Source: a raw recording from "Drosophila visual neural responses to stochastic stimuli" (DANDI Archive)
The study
The authors alter ion channel expression in single cell types of the fruit fly motion-detection circuit and ask how the timing of these inputs bears on the speed tuning of the direction-selective T4 (light edges) and T5 (dark edges) cells. T4 receives excitation from Mi1 and Tm3 and inhibition from Mi4 and CT1.

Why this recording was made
It is one of many from manipulated and control flies, not chosen for what it shows. This living female overexpresses the potassium channel slowpoke in Mi1 (T4T5_GC6f_Mi1_Slo). T4 and T5 in the optic lobe carry GCaMP6f (brighter when calcium rises), imaged by two-photon at 930 nm. Left: fluorescence, fixed contrast. Right: dF/F against each pixel's 25th percentile in this clip, black -38.7% to white +208.7%, so mid-dark grey is no change. 195 frames, 0 to 59.69 s, about 0.31 s apart, each averaging 4 raw frames (raw 1-780 of 12762); the 13 Hz rate is assumed, as a header says 3 Hz. Smoothed 1 px. The stimulus in this clip is not stored; horizontal stripes or uniform flicker are probably stray stimulus light. Motion correction can leave black margins and jumps; 10 raw frames were moved back. No scale; orientation uncertain.

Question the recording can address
Does calcium signal in the T4/T5 neurons change during this minute, and if so where and when?

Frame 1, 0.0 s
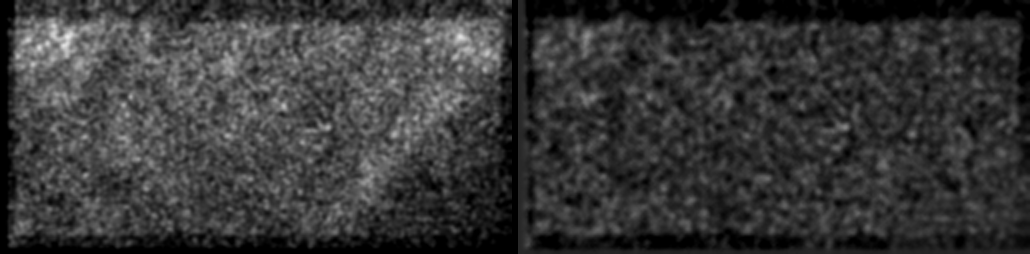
T4 and T5 are the first direction-selective neurons in the fly's motion pathway, and GCaMP6f in both reports their calcium here. From other work, T4 dendrites in the medulla and T5 dendrites in the lobula each sample neighbouring points of visual space, and their axons run to four lobula plate layers, one per preferred direction. T4 compares fast central excitation from Mi1 and Tm3 with Mi4 and CT1 inhibition from offset points, so the relative timing of these inputs helps set which edge speeds drive it best. Slowpoke is a calcium-activated potassium channel; extra copies in Mi1 probably repolarize that cell sooner and shorten its signal. Mi1 itself is unlabelled, so any effect must be read through T4, while T5, which Mi1 does not feed directly, shares the same reporter.

At the start the T4/T5 processes are near their resting calcium level: dF/F is close to no change across the neuropil, with only fine speckle that looks like photon noise. Resting fluorescence is diffuse, strongest in two patches at opposite ends of one edge and along an oblique band bordering dimmer tissue. These probably reflect denser labelled arbors, but I cannot assign them to medulla, lobula or lobula plate, or separate T4 from T5.

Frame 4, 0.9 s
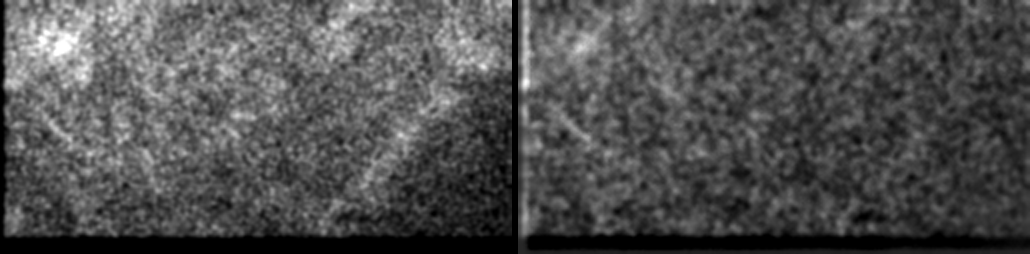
T4/T5 calcium signal appears to rise across most of the neuropil in the first second, without a sharply localized response. Mean dF/F climbs from about 9% to 31% by 0.9 s, most strongly in and around the brightest patch. In four of five other flies from this dataset, the signal also rises within the first second of recording, so a shared cause such as the display or laser coming on is probable. T4 and T5 could be answering that light, but the dim tissue beyond the oblique band brightens briefly too, so stray light may contribute.

The brain or its correction is also shifting. By 0.3 s the field has moved, bringing in more bright neuropil along one edge, and its margins move again by 0.9 s. The oblique band blurs at 0.6 s and sharpens at 0.9 s, when a thin process near the brightest patch becomes distinct. It could have come into focus or filled with calcium, and one frame cannot say which. Nothing yet bears on Mi1 slowpoke.

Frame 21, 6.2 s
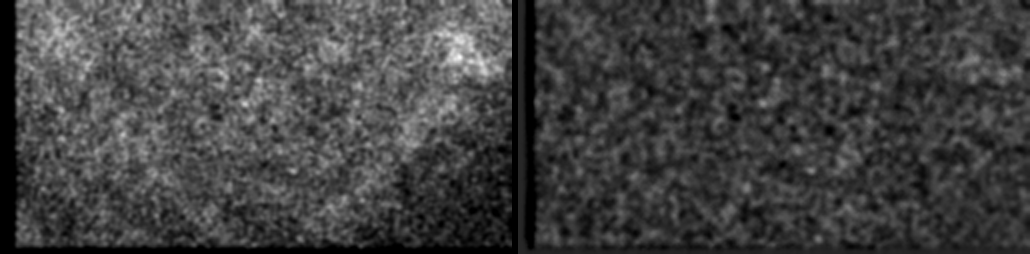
The T4/T5 population settles back toward its resting calcium level, with mean dF/F falling from about 31% at 0.9 s to 14% at 4.0 s. In the other flies that began with a rise, it also declines over these seconds, so the decay probably follows a shared onset of light rather than this brain slipping out of focus. In the brightest patch the signal stays above baseline through 1.8 s, shrinks to a compact spot at 2.8 s and has largely faded by 3.7 s; at 6.2 s its raw fluorescence is dimmer too. Falling calcium would give such a decline, although adaptation to stray light could resemble it, and small shifts may explain why the thin nearby process comes and goes.

A small mid-neuropil patch brightens at 1.8 s, holds its place through 2.5 s and is gone by 2.8 s. A brief calcium event in a few arbors is a reasonable reading, because GCaMP6f can rise and fall within a second, but it is weak and occurs only once here. At 6.2 s the patch at the opposite end is only slightly raised, as the field moves.

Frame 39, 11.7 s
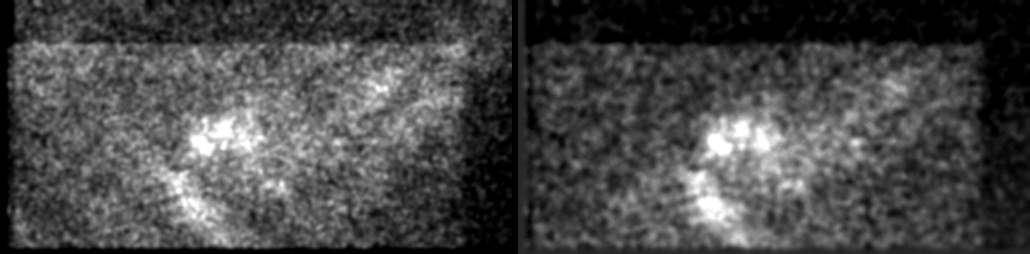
T4 and T5 stay near resting calcium until 10.8 s, then a strong local response begins beside the foot of the oblique border, where that border meets the field edge. A soft patch lights there at 11.1 s, becomes a bright cluster with bands alongside at 11.4 s, and by 11.7 s the activity lies farther into mid-neuropil as rounded spots plus an elongated band. Local dF/F climbs from about 40% to 190% in 0.3 s, as expected when calcium fills axon terminals or dendrites.

The active site moves away from the border from frame to frame. T4/T5 terminals form a topographic map of visual space in the lobula plate [PMC5047565], so an edge crossing the fly's view would probably produce this advance by driving one group of columns after another. In five other flies of this dataset, three of them controls, responses also start or grow at about 11–12 s, which fits a stimulus at a common time.

The correction margin at 11.7 s shows a large shift in that frame. The fly may have moved, or the correction may have chased the bright arbors; the landmarks that remain visible lie close to their usual places. The faint spot in the first patch at 8.9–9.8 s was weak and brief.

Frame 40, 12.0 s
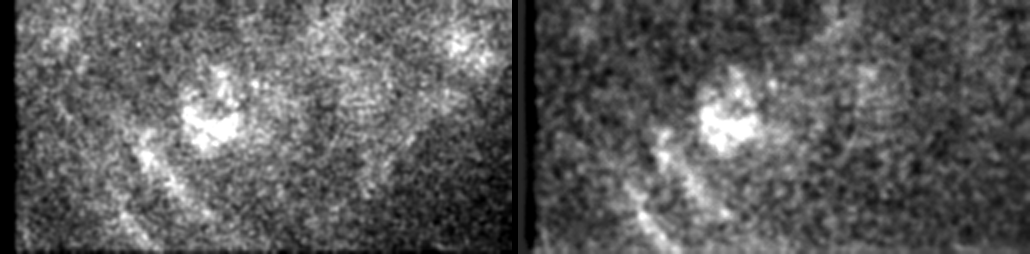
The calcium response moves another step through the T4/T5 arbors. The cluster, now a ragged ring of spots with dim gaps, lies farther from the foot of the oblique border than at 11.7 s, while the first-lit arbors at that foot have fallen from about 190% to 50% dF/F since 11.4 s. Sites ahead brighten as sites behind decay, which is how a retinotopic sheet of cells would follow a moving edge.

The old landmarks hold their places: the patches at opposite ends of one edge and the oblique border match their appearance in quiet frames, shifted by less than about 1% of the field width. The arbors therefore did not light up because the whole field slid sideways, and a large change of depth should have altered those landmarks too. The end patches are far less raised than the ring, so the drive is local rather than population-wide.

The neighbouring strand now resolves into two thin, nearly parallel processes. Calcium probably reveals them against a dim resting background, although the large frame shift at 11.7 s blurred that view and makes fine comparison of their shapes uncertain.

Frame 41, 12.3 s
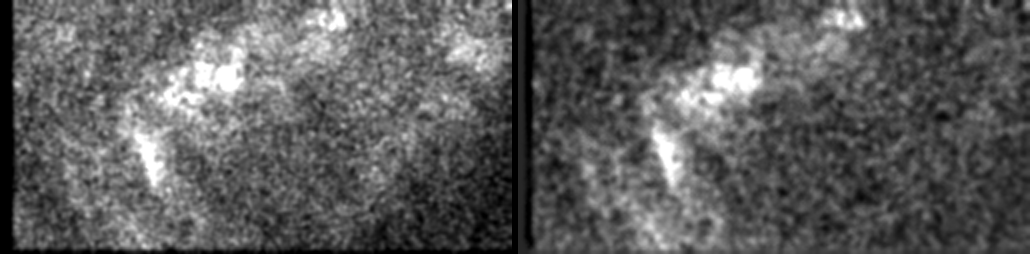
Calcium now peaks in the next set of T4/T5 arbors along the same path. Bright spots appear beyond the ring, toward the edge with the end patches, and another bright group lights farther along an arc. The end patches and oblique border barely move and keep their usual appearance, so neither sideways drift nor a large depth change readily explains the step.

The ring does leave a GCaMP6f tail. A site in its middle falls from about 163% to 93% dF/F in this 0.3 s, while its side nearer the border falls faster, from 193% to 62%. Active sites in other flies of this dataset fall about as fast, so this rate gives no reason to invoke focus. The decay trails behind the advancing bright zone, as it would if excitation had already passed those columns.

The paired thin strands have become one thicker wedge plus a faint haze. Different arbors probably hold calcium now, and a small local deformation could add to the change of shape. A moving edge crossing the fly's view is the most probable drive, but the stimulus is not stored, so its kind and direction are inferred.

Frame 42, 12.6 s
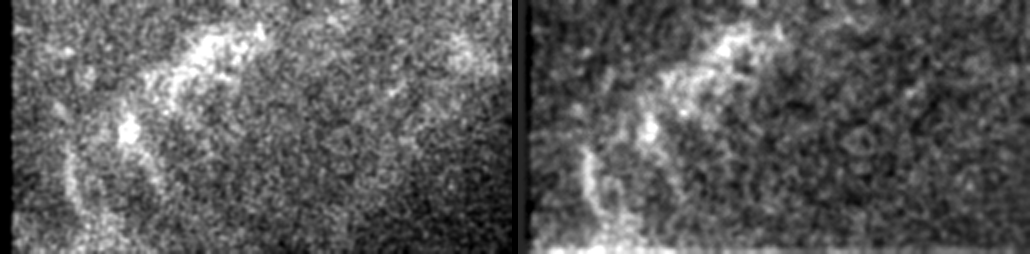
The T4/T5 response continues along its path, away from the oblique border and toward the far side of the neuropil. The spots that were brightest at 12.3 s give way to a more continuous band along the arc, where local dF/F is still about 140%. The wedge is now a compact spot trailing a faint thin process, while another slender process lights on its outer side, leading into bright tissue at the field edge. The bright dF/F rim there is at least partly a motion-correction margin.

The active zone is a long front rather than a point, reaching both toward the edge with the end patches and toward the opposite field edge. New processes on its outer side therefore fit one front crossing the map, and a front may curve because the arbors themselves are curved or because several layers are cut at once.

The oblique border keeps its usual appearance and lies within about 1.5% of the field width of its resting place. A slight shift could sharpen or blur a thin neurite, but it should not make successive groups of arbors brighten in spatial order.

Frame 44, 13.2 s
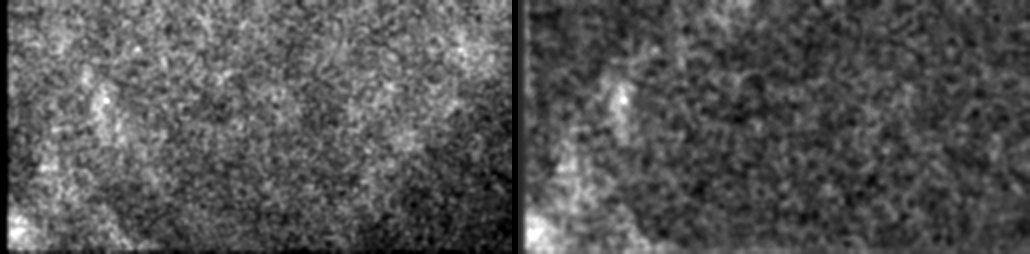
The T4/T5 response reaches the side of the neuropil opposite the oblique border and fades there, completing a crossing that took about 2 s. By 12.9 s the arc has broken into weaker fragments plus a bright group at the field edge, while the compact spot has become two short parallel profiles. The outer slender process is sharp, with a round spot beside it that could be a varicosity or a neurite in cross-section. By 13.2 s the arc and slender process have faded, leaving a soft, raised patch near the paired profiles and bright tissue at the adjoining corner.

The last-lit sites sit at the far end of the path, and sites passed earlier are already back near rest: the middle of the former ring is at about 11% dF/F by 12.9 s. This succession fits a wave of calcium entry with GCaMP6f clearing behind it. Small shifts may explain why individual thin processes sharpen or vanish within one frame.

The response shows that this fly's T4 and T5 cells can be driven strongly. It cannot show whether slowpoke in Mi1 alters T4, because T5 shares the reporter and the stimulus speed and polarity are unknown.

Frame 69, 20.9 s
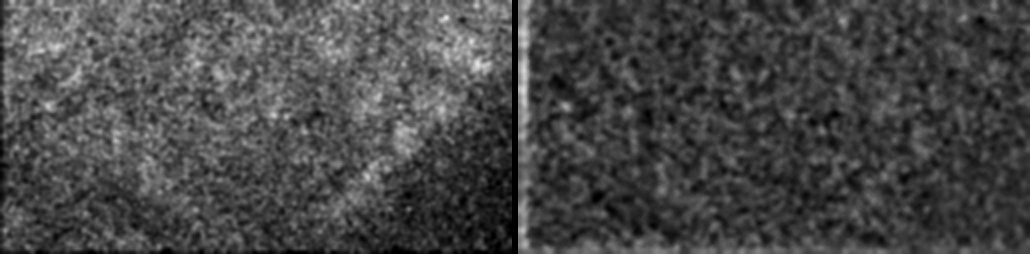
T4 and T5 return to resting calcium and mostly stay there, so the drive that crossed the neuropil was brief. The soft patch at the far side has largely gone by 14.5 s, fading over about a second as GCaMP6f would after calcium entry stops. A weaker, diffuse rise overlaps with it, strongest in the neuropil just inside the oblique border and its end patch, and has mostly faded by 15.7 s. Local dF/F there reaches roughly 60%, but no sharp arbors appear and no front is clear. It could be a second, weaker response among cells near the border or a shared change in light. Small shifts continue, yet the border looks as it does in quiet frames, so movement alone is a poor explanation.

From 17.2 to 20.9 s dF/F is nearly uniform, while the oblique border and the end patch beside it persist. The neurons are therefore either undriven or driven too weakly to see. This quiet stretch shows the resting state against which the earlier response stands out.

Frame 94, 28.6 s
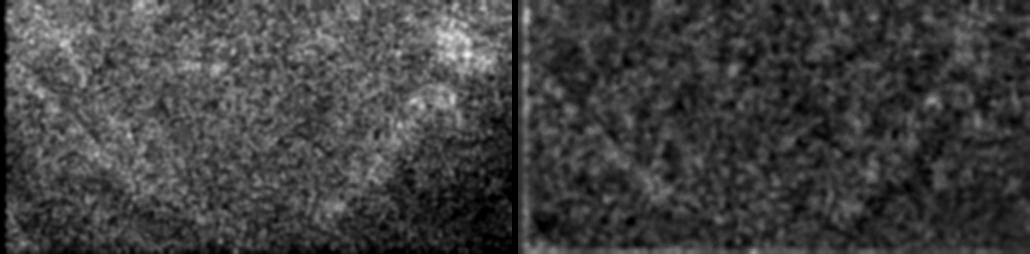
A second, weaker wave of calcium crosses the T4/T5 arbors between about 23.1 and 24.9 s, in the same direction as the one from 11.1 to 13.2 s. At 23.1 s signal lines the oblique border, at 23.4 s a patch lights near its foot, and at 23.7 s the activity reaches mid-neuropil. By 24.0–24.3 s several faint, nearly parallel processes and a small compact group are raised on the side opposite the border, and most has faded by 24.9 s. Local dF/F reaches only about 50–80%, less than half of the first response.

The repeated order fits a second stimulus that again moves across the map, perhaps one of lower contrast, other speed or less preferred direction. In most of the other flies examined, signals also rise at about 23–25 s, which supports a common visual cause. Small shifts accompany the wave, but they cannot easily carry activity from one side to the other.

The cells are then quiet. A thin, straight line is faintly distinct opposite the border at 25.5 s and again at 28.6 s, only slightly raised. At 28.6 s the field has shifted and the border also looks crisper, so a neurite bundle or neuropil edge entering the plane is the better explanation there.

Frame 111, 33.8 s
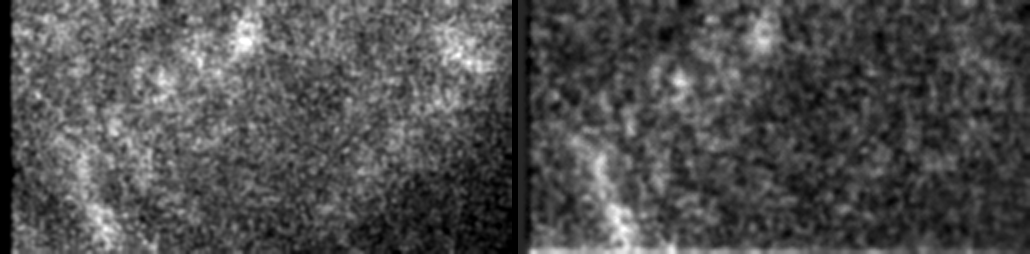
T4 and T5 sit near resting calcium until 32.6 s, then a strong response begins on the side opposite the oblique border, where the 11.1–13.2 s wave ended. By 29.5 s the thin line there has faded as the field shifts, in keeping with a focus effect. At 32.9 s one compact group of arbors rises to about 155% dF/F. It dims in place to roughly 70% at 33.2 s and 30% at 33.5 s, a decline that fits GCaMP6f clearing after calcium entry. An elongated strand then brightens near the adjoining field edge, and by 33.8 s spots string from it toward mid-neuropil and the edge with the end patches.

The end patch and oblique border stay within about 1.5% of the field width of their usual places and remain recognizable. Drift of the whole field therefore cannot explain arbors lighting in turn. All five other flies examined also show raised signal between about 33 and 35 s, so a common stimulus is probable.

The activity is spreading inward from the opposite side this time. A moving edge travelling the other way would do that, though its direction is inferred from the cells alone.

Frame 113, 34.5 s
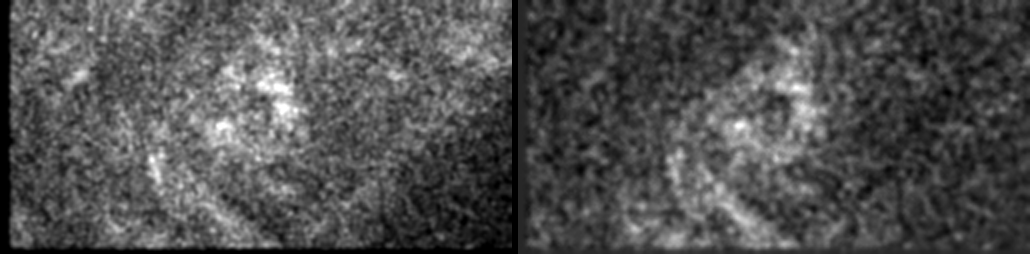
The T4/T5 response is retracing the path of the first wave in reverse. At 34.2 s a short wedge nearer mid-neuropil is joined by a faint curved process to the bright spot near the edge, much like the wedge and arc at 12.3 s. By 34.5 s a ragged ring of spots surrounds a dim centre beside thin processes, much like 12.0 s. Frame by frame from 32.9 s, the pattern of active arbors best matches progressively earlier frames of that episode.

A section moving back through a fixed stack of arbors could reverse such an order, but the oblique border stays close to its place with nearly its usual appearance. In the other flies where a path can be followed through both episodes, activity also runs in roughly opposite directions at 11–13 and 33–35 s. Visual motion that reverses direction explains this across brains, whereas one brain's wobble does not.

Opposite directions should recruit different T4/T5 subtypes in different lobula plate layers, so the same columns may be active through different cells here. The layers cannot be told apart in this view.

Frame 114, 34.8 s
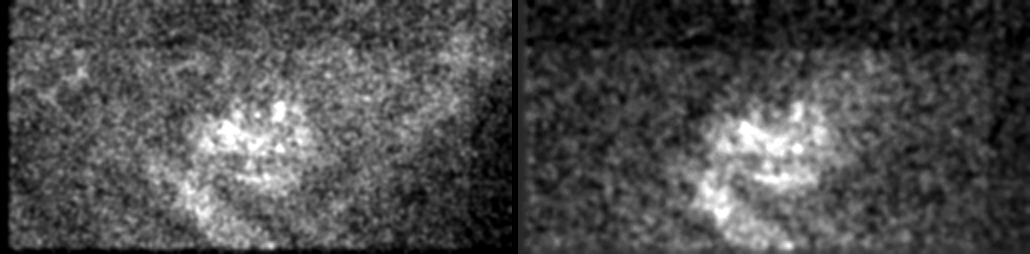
The T4/T5 response reaches its brightest point of this episode as it crosses mid-neuropil. Within 0.3 s the ragged ring gives way to a compact group of rounded spots near the top of the dF/F range, with a short bar below it, while the thin processes alongside merge into a broad band. The pattern closely matches 11.7 s, just before the ring in the first wave and just after it now. The reversal therefore extends one step further, as expected if an edge is crossing the same columns the other way.

This frame also shifted, as at 11.7 s: the darkened strip along one edge is a correction margin, so several tissue positions may be blended and the filled-in centre of the ring need not mean newly active processes. The shift occurs twice when similar arbors are brightest. The correction may have been drawn to them, or the fly may have moved in response to the stimulus. Blending alone should not make the cluster brighter, so calcium remains the better account of its intensity. The neuropil closest to the oblique border is less affected, so the response is still local.

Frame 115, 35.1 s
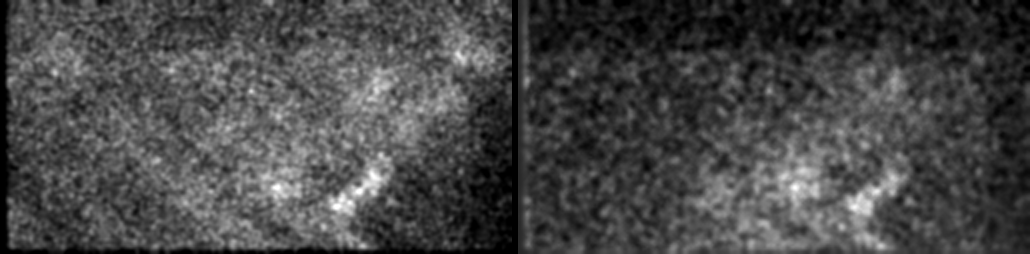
The T4/T5 response moves on toward the foot of the oblique border, leaving mid-neuropil behind. The cluster's former site drops from about 131% to 39% dF/F in 0.3 s and the band beside it vanishes, but arbors nearer the border foot remain strongly raised at about 117%. A short, curved process brightens along the border itself. The active zone has therefore shifted rather than simply ended, and it now lies where the first wave began at 11.1–11.4 s, continuing the reversed order.

The fall in the cluster is fast, yet after the strongest responses in this and the other flies many sites lose half or more of their signal from one frame to the next. Such a drop fits GCaMP6f clearing once excitation has passed. The border process differs in place and orientation from the lost band, so it is not that band drifted sideways.

The darkened strip along one edge shows that this frame, too, was shifted by the correction. Some of the border process's sharpness could come from focus, but its place at the leading edge of the sweep makes calcium entry more probable.

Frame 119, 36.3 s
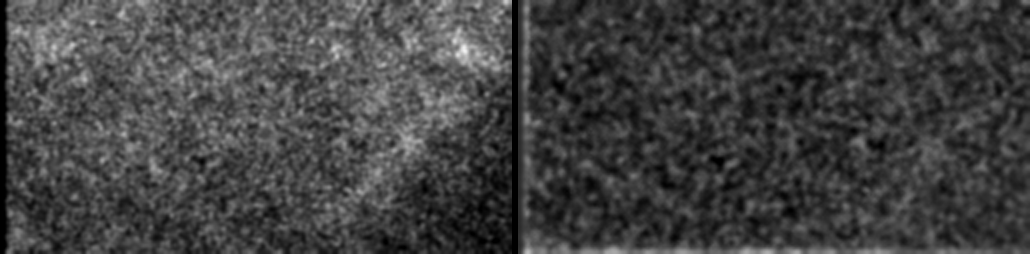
The T4/T5 wave ends at the oblique border and the population returns to resting calcium, about 2.5 s after the response began at 32.9 s. At 35.4 s only the arbors along the border remain raised: the curved process has shrunk to two small spots on its former path, while the site near the border foot has fallen from about 117% to 24% dF/F. By 35.7 s only the broad, dim border remains, and dF/F stays near no change through 36.3 s with the end patch still visible.

The border process dims roughly in place, as clearing GCaMP6f would, although a slight shift may have broken it into spots. Its timing is as telling as its shape, because it lights last in a sequence that crossed the neuropil from the opposite side.

The quick return to rest suggests that each group of cells is driven only while the stimulus passes its part of the visual map. The episode gives a T4/T5 population response but does not separate T4 from T5 or test Mi1 slowpoke.

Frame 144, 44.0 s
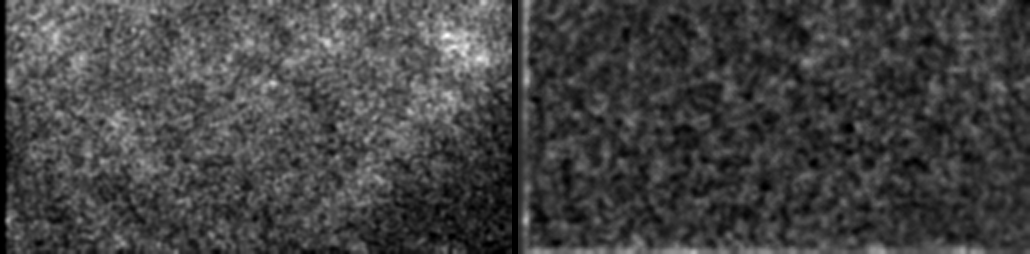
T4 and T5 stay near resting calcium for most of these eight seconds, and the bright front does not return. A weak, diffuse rise appears just inside the oblique border at 36.9–37.2 s, when the border also looks slightly brighter, and fades by about 38 s. Mean dF/F gains only about 10 percentage points and no sharp arbors stand out. A few cells near the border may be weakly driven, but the other flies show no equally clear event then, so its cause is uncertain.

The neuropil inside the border is only slightly raised again at 38.8 s. At 40.0 s a faint increase lies mainly between mid-neuropil and the border, on the side nearer the end patches, and ends along a nearly horizontal line. That shape suits stray light or a brief artefact better than calcium entry into particular arbors, and it has gone by 41.5 s. The end patch and border persist throughout. The quiet stretch shows that these neurons are not under strong, sustained drive here; nothing tests Mi1 slowpoke.

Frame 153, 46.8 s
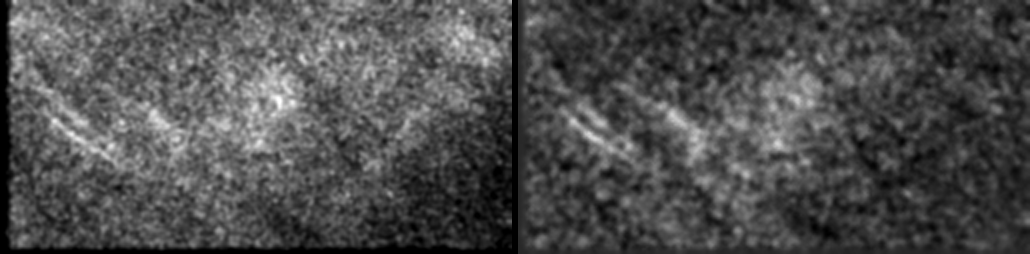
T4 and T5 calcium rises weakly in one patch just inside the oblique border, then strongly in arbors farther away. The patch brightens at 44.3–44.6 s, is near baseline at 44.9 s, returns most compactly at 45.5 s and has mostly faded by 45.8 s. It lies roughly where weak rises were seen near 14.5 and 37.2 s, so cells serving that part of the map may be driven repeatedly, though it never resolves into sharp arbors.

A new response opens at 46.2 s with a faint streak in the neuropil opposite the border. At 46.5 s a compact ring of bright spots appears in mid-neuropil, with a diffuse strand beside it. The ring is smaller than those of 12.0 and 34.5 s and lies nearer the edge with the end patches. By 46.8 s it has become a broader diffuse group, and two thin parallel processes plus a shorter one stand out on the side opposite the border. The border is still recognizable and close to its place, so calcium entry is the better explanation, although focus may affect how sharp the thin lines look. Signals in several other flies also change during 46–47 s, which suggests another stimulus at a common time.

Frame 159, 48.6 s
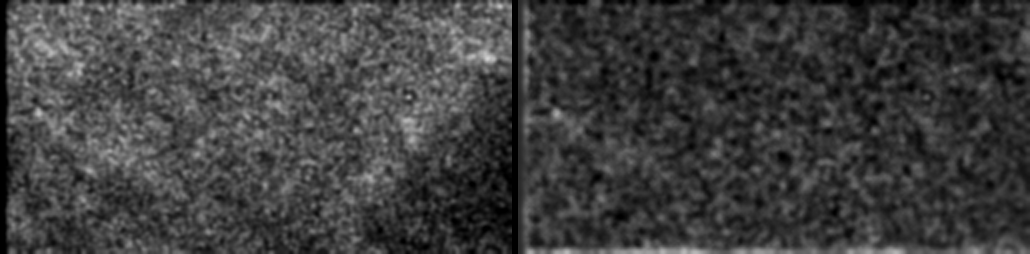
The third strong T4/T5 response peaks at about 47.1 s and then fades. The two thin parallel processes give way to one thicker, brighter strand opposite the oblique border, while raised mid-neuropil signal spreads toward the border foot and forms a second band there. By 47.4 s the strand is a thin, dimmer line and the remaining diffuse signal lies nearer the border, where the tissue is still faintly raised at 48.3 s. The signal therefore spreads both ways from mid-neuropil more than it travels as one narrow front, unlike the two earlier strong waves. Wider or faster motion, or motion along another axis of the map, could produce that pattern.

The line fades more slowly, staying thin and close to its place through 48.0 s, with only a small spot left at 48.6 s. GCaMP6f clearing after local calcium entry fits this decline. A similar faint line at 28.6 s went with a shift, so the line may be a neurite bundle that small movements make more or less visible, with calcium raising its brightness here. The response is real evidence of T4/T5 drive but does not isolate T4 or test Mi1 slowpoke.

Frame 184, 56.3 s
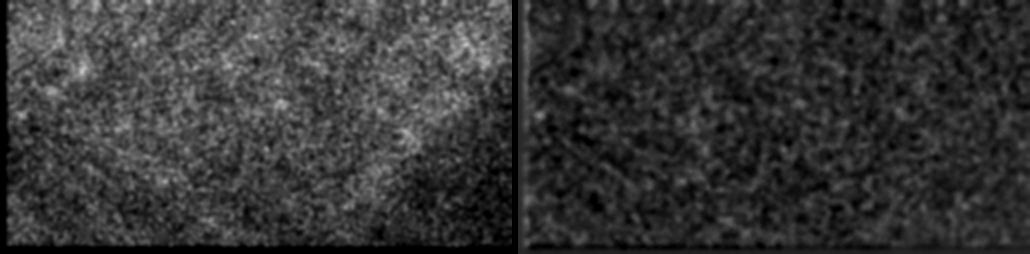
T4 and T5 stay near resting calcium for these eight seconds, and no front crosses the neuropil. The small spot left from the fading line opposite the oblique border is gone by 49.8 s. The border and the end patch beside it persist with little change in dF/F, so the section probably stays near its usual depth despite small shifts. The patch just inside the border shows no clear further rise, so the repeats at 44.3 and 45.5 s do not continue as a regular response.

A small mid-neuropil patch is slightly raised at 51.1 s but absent at 52.3 s, too weak and brief to call a response. By 56.3 s a faint line is just visible opposite the border, where earlier lines appeared, and it is barely above baseline. The arbors that were bright during the waves are therefore silent when they are not driven. This is what visually evoked activity would look like between stimuli, although no stimulus record is available to confirm the pauses. Quiet frames cannot show whether Mi1 slowpoke alters T4.

